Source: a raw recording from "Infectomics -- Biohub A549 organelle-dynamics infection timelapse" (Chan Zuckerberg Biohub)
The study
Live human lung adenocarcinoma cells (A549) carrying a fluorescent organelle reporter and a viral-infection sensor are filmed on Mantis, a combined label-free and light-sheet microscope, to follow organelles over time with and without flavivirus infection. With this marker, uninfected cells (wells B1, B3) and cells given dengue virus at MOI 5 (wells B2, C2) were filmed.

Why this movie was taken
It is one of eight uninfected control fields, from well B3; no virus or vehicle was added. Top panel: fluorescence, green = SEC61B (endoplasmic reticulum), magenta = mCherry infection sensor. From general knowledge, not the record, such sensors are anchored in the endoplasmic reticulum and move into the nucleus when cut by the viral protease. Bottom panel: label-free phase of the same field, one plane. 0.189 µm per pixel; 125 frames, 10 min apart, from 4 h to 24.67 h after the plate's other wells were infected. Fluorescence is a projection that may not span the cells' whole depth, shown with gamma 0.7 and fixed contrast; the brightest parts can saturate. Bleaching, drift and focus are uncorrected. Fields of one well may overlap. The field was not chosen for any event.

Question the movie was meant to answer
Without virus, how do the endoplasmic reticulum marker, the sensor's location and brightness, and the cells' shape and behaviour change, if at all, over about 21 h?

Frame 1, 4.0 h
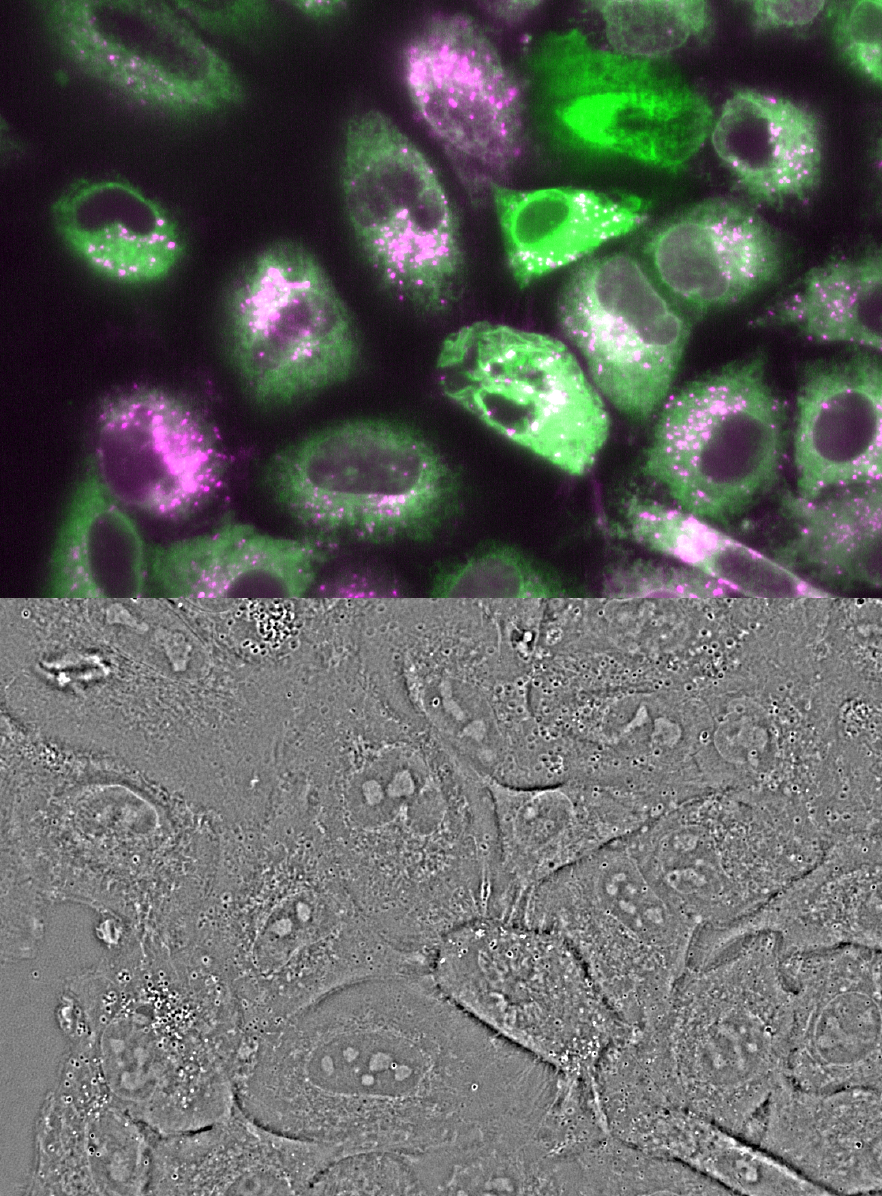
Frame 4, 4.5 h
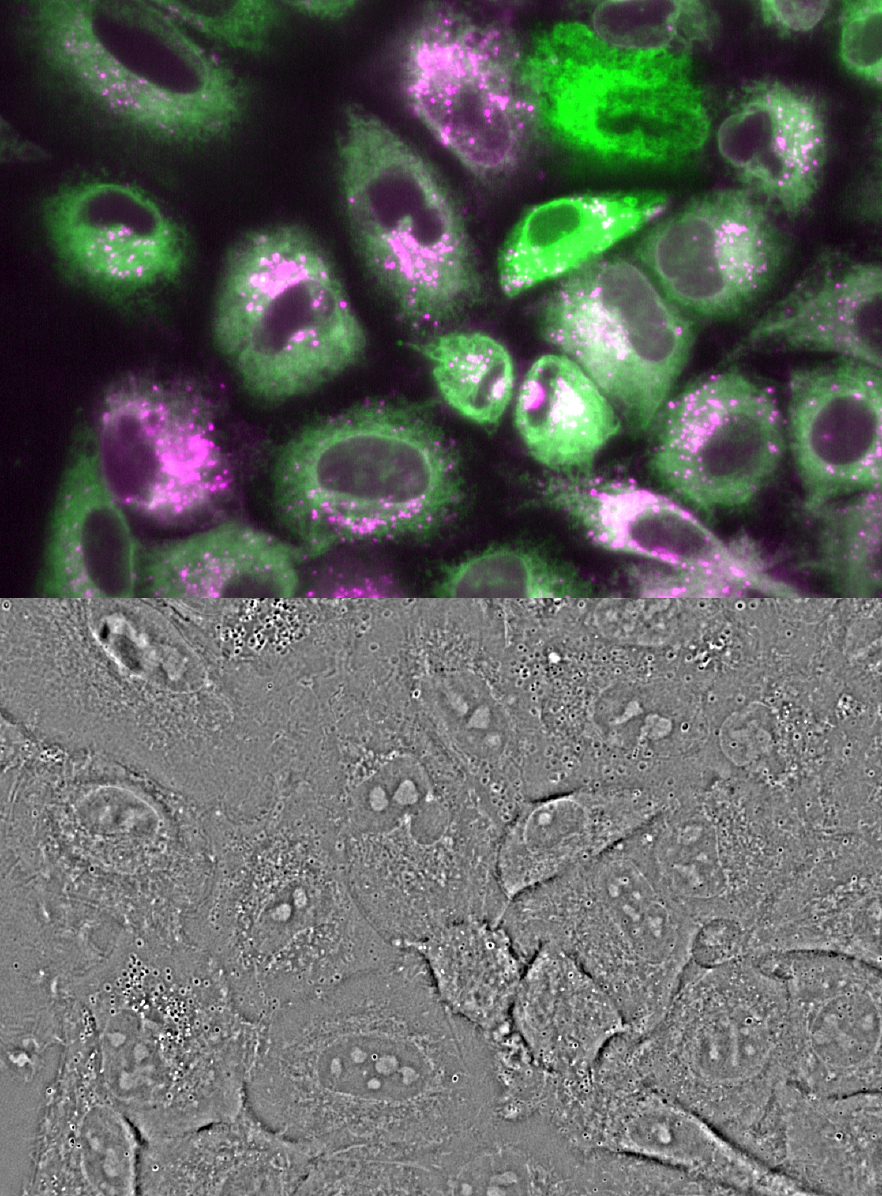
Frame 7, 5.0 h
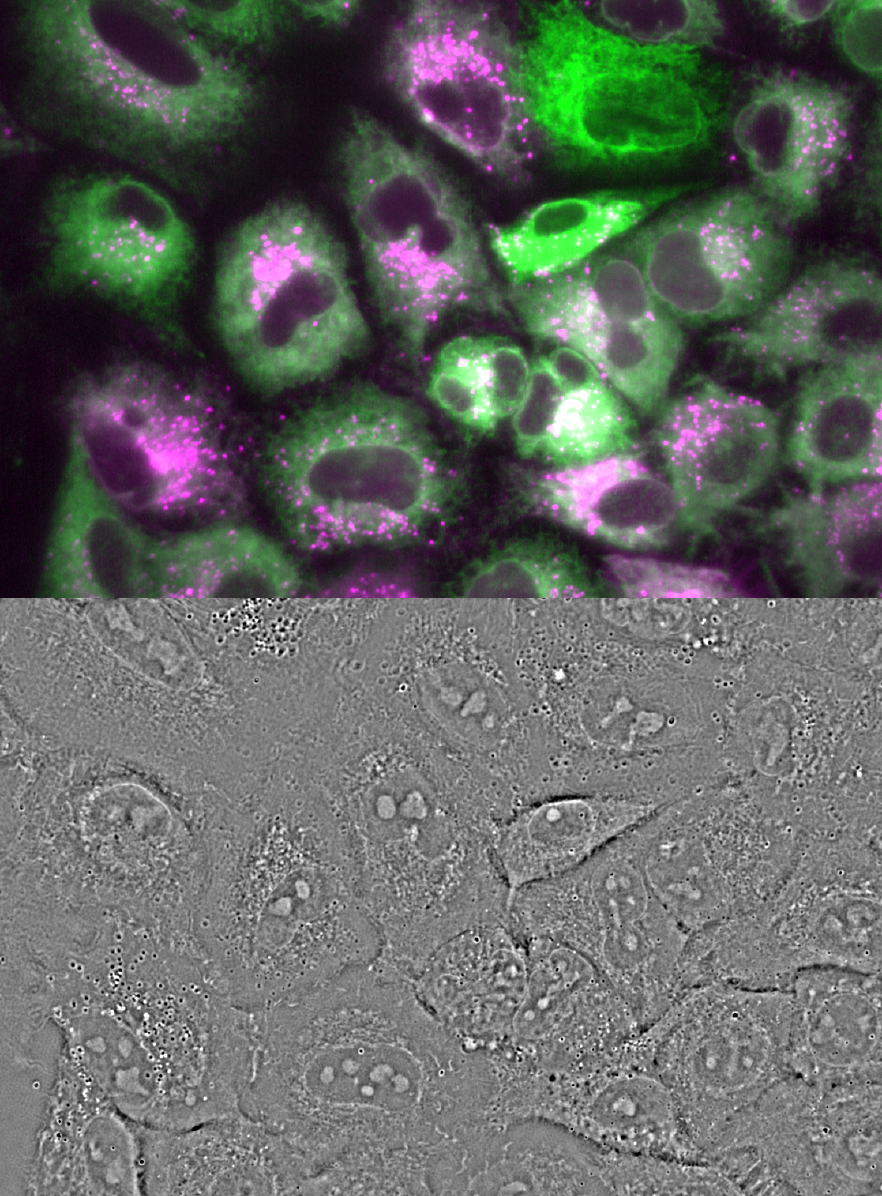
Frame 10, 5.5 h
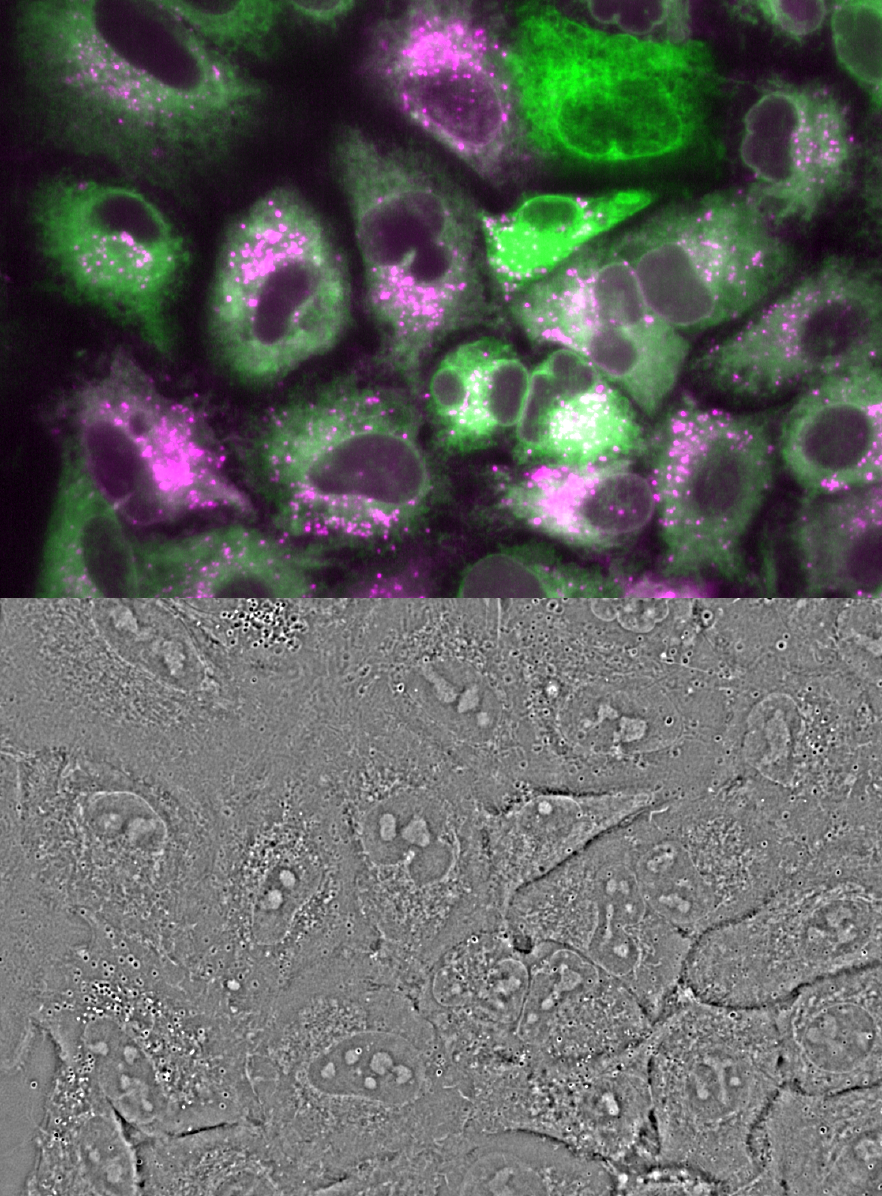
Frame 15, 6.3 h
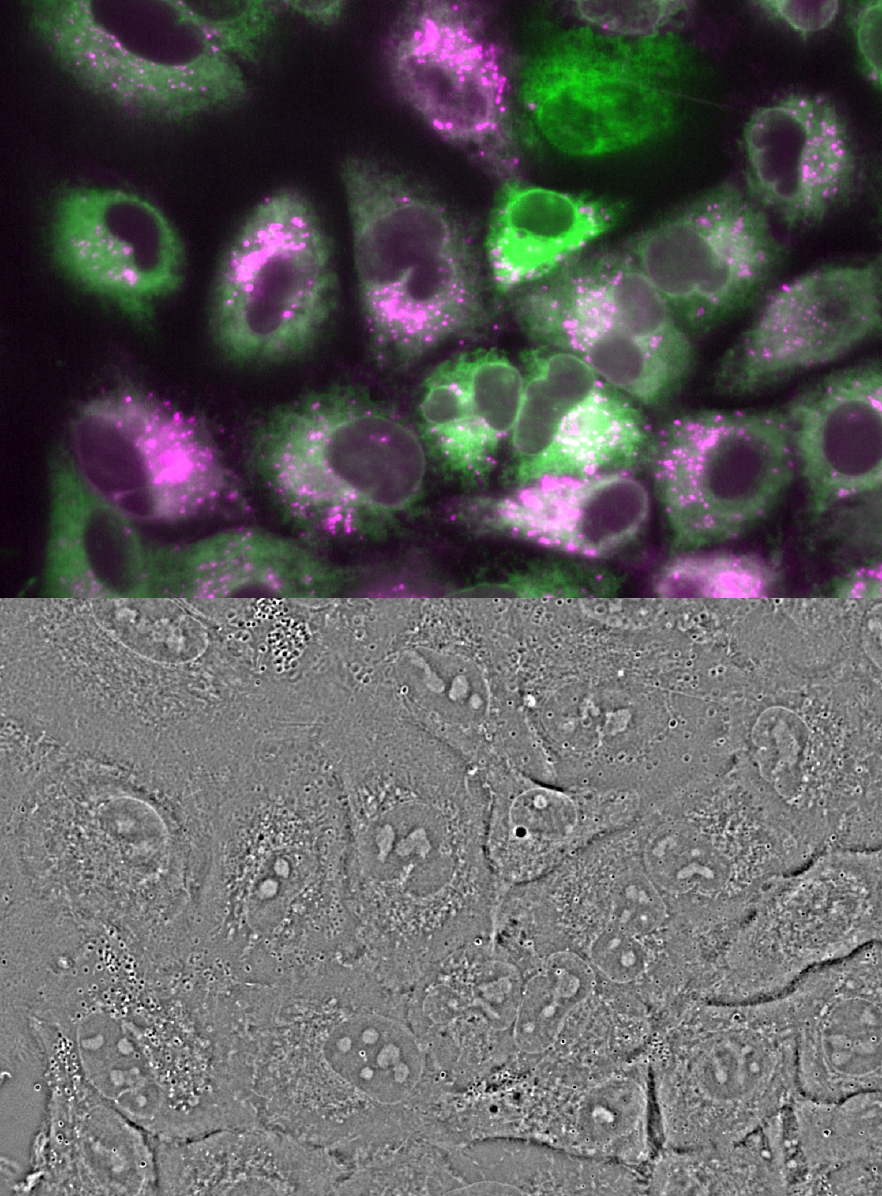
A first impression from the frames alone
Both daughters of a strong SEC61B expresser keep folded or seamed nuclei from mitotic exit to about 23 h. Seen: at 4.0 h the mother's SEC61B lies in sheets around irregular dark zones. By 5.0 h each daughter has two nuclear profiles. ER-lined seams then come and go. In the larger daughter a seam lies along the nucleus near 12-13 h, fades by 14.2 h, returns at 16.2 h, runs across the nucleus at 21-23.3 h and is gone at 24.0 h. The changing orientation means either that the nucleus turned with one fold or that new folds form at a predisposed nucleus. Known: ER is normally cleared from mitotic chromosomes, and membrane left among them can cause misshapen nuclei. Inference: excess or SEC61B-loaded ER at mitosis may have seeded a lasting envelope defect in both sisters. Against a strict link, a weaker SEC61B daughter of the fourth division also briefly shows two profiles.

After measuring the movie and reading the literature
Folded nuclei are common here; SEC61B link unsupported
Two sister cells with very high levels of an endoplasmic-reticulum marker show creased, lobed nuclei after dividing, but split-looking daughter nuclei also appeared after 6 of 11 other divisions of much dimmer cells, so no link to the marker is shown; only the unusually long creasing in both sisters was not seen again.

What cannot be tested comes first. This is one mother and two daughters, without DNA or lamin label or z-stacks, and no other divider measured comes near her SEC61B level (0.95 linearised, 21% of pixels saturated, against 0.07-0.26).

The mother is in mitosis when the film begins, its ER in sheets around irregular dark areas. Both daughters form lobed nuclei that look like two profiles at 5 h. In the larger the lobes open by about 7 h; in the smaller they join but stay visible for hours. The larger nucleus later shows an ER-lined seam at about 11-14 h, is smooth at 14.2-15.8 h, and creases again at 16.2 h and 20-23.3 h. The seam is also in the mCherry channel, and part of its flicker follows focus. So the observation is largely right, but 'keeps to 23 h' overstates it.

The first reader left open whether one fold turned or new ones formed. The nucleolar axis swings to 73-113 degrees while the seam stays within about 17 degrees of horizontal. A fold rotating rigidly in the image plane is excluded. The closed phase outline and apparently unbroken nucleolus suggest a surface groove or ER above or below the nucleus. Projection could therefore have produced the late seam, but hardly the early lobes, which have their own outlines in phase.

ER or SEC61B overload as the cause is not supported. Six of 11 other uninfected divisions gave at least one two-profile daughter (7 of 22 daughters), from mothers at least 3.6 times dimmer where measured. In shuffled tiles 19 of 76 and 13 of 75 nuclei were lobed, cleft or seamed, without detectable SEC61B difference (p = 0.24, 0.70). A cell below its field's median SEC61B kept a cleft for nearly 15 h.

Some counts lean the other way. Both sisters had two profiles in only 1 of those 11 divisions, briefly, and long recurring seams in both in 0 of 11, most followed for only about 4 h. At 10.5 h the brightest third had somewhat more lobed nuclei (8 of 25 against 11 of 51, p = 0.40). A modest effect, or one confined to extreme expression, is not excluded.

No paper accompanies the record, and one search found none. Wrinkles that come and go in untreated epithelial cells are published (PMC13650492), as are invaginations from mitotic exit or interphase (PMC9243388). Membrane retention deforming nuclei is known for LAP1 (PMC7773337). What is left as new is one striking sister pair; the rest is ordinary nuclear folding.

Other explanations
(a) SEC61B or ER load seeded a lasting envelope defect: about 7%. For: strongest expresser, ER sheets near chromatin, 2 of 2 daughters, long recurrence. Against: two-profile daughters in 6 of 11 dimmer divisions, no detectable brightness link, seam not rigid with the nucleus.

(b) Large, polyploid or missegregating mother, independent of SEC61B: 15-20% as a contributor to the early lobes. For: large mother; both sisters of another cell do the same. Against: no bridge or lagging mass resolved; no DNA marker, so untested.

(c) Projection, ER over or under a smooth nucleus: about 25% for the late horizontal seam, low for early lobes. For: closed outline and unbroken nucleolus at the seam, seam near-horizontal while the nucleus turns, focus dependence. Among strong coherent ridges in other nuclei 19 of 64 lie within 18 degrees of horizontal, about 13 expected, a slight excess. Against: early lobes have their own outlines in phase; most ridges elsewhere are not horizontal.

(d) Scan or stripe artefact: <5%. Seams are curved at frames 42-58 and confined to nuclei; coherent ridges in 124 other nuclei spread over all angles (30, 27, 15, 24, 28 per 18-degree bin).

These overlap and need not sum to 100%.

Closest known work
Nearest, PMC13650492 (opened): nuclear wrinkles in untreated epithelial cells (MCF10A, lamin B1) are transient at low density and longer-lasting under confinement. Same: folds that come, go or last. Differs: no SEC61B dose, no mitotic-exit pair, no A549 in the passages read. Left as new here: only a description of one bright sister pair.

PMC9243388 (opened): review; invaginations may persist when membrane fusion precedes chromatin decondensation at mitotic exit, and also form in interphase. Same: both routes. Differs: no SEC61B time course; no A549 passage returned.

PMC7773337 (opened): LAP1 overexpression prevents membrane removal from mitotic chromatin and deforms nuclei; other inner nuclear membrane proteins at comparable expression do not. Same: proposed mechanism. Differs: SEC61B not among those named in the passages read.

PMC9066052 (abstract only): endomembranes ensheath misaligned chromosomes, raising missegregation. Differs: no lasting folds in the abstract.

PMC4852765 (abstract only): TMEM170A levels alter ER and envelope shape. Differs: another protein.

PMC13761373 (abstract only): nuclear blebs typically form within 12 h of mitotic exit. Differs: herniations, not folds.

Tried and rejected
- Automated solidity vs SEC61B, six time points, five uninfected movies: rho 0.07-0.23, none p<0.05. Ridge score vs SEC61B: rho -0.08 to -0.28, p<0.05 at four of six; not used as evidence because it is divided by ring-to-nucleus contrast.
- One rigid fold turning in-plane: rejected. Single-channel noise: rejected.
- A check angles discarded (axis convention).
- 84 tiles were drawn at each time from 89 and 95 segmented nuclei, 8 and 9 unusable tiles dropped. At 20.5 h the smaller daughter was scored not lobed and the larger seamed.
- Tiles include an infected field; uninfected-only counts are in a check. Fields may overlap, so nuclei are not independent.
- Event 'field_C_2_001000 frame 17' in a check missed its cell and is not counted. Divisions were found in coarse montages and scored unblinded, so the list is incomplete.
- Ridge strengths in a check use a smaller disk than checks and are not compared with them.

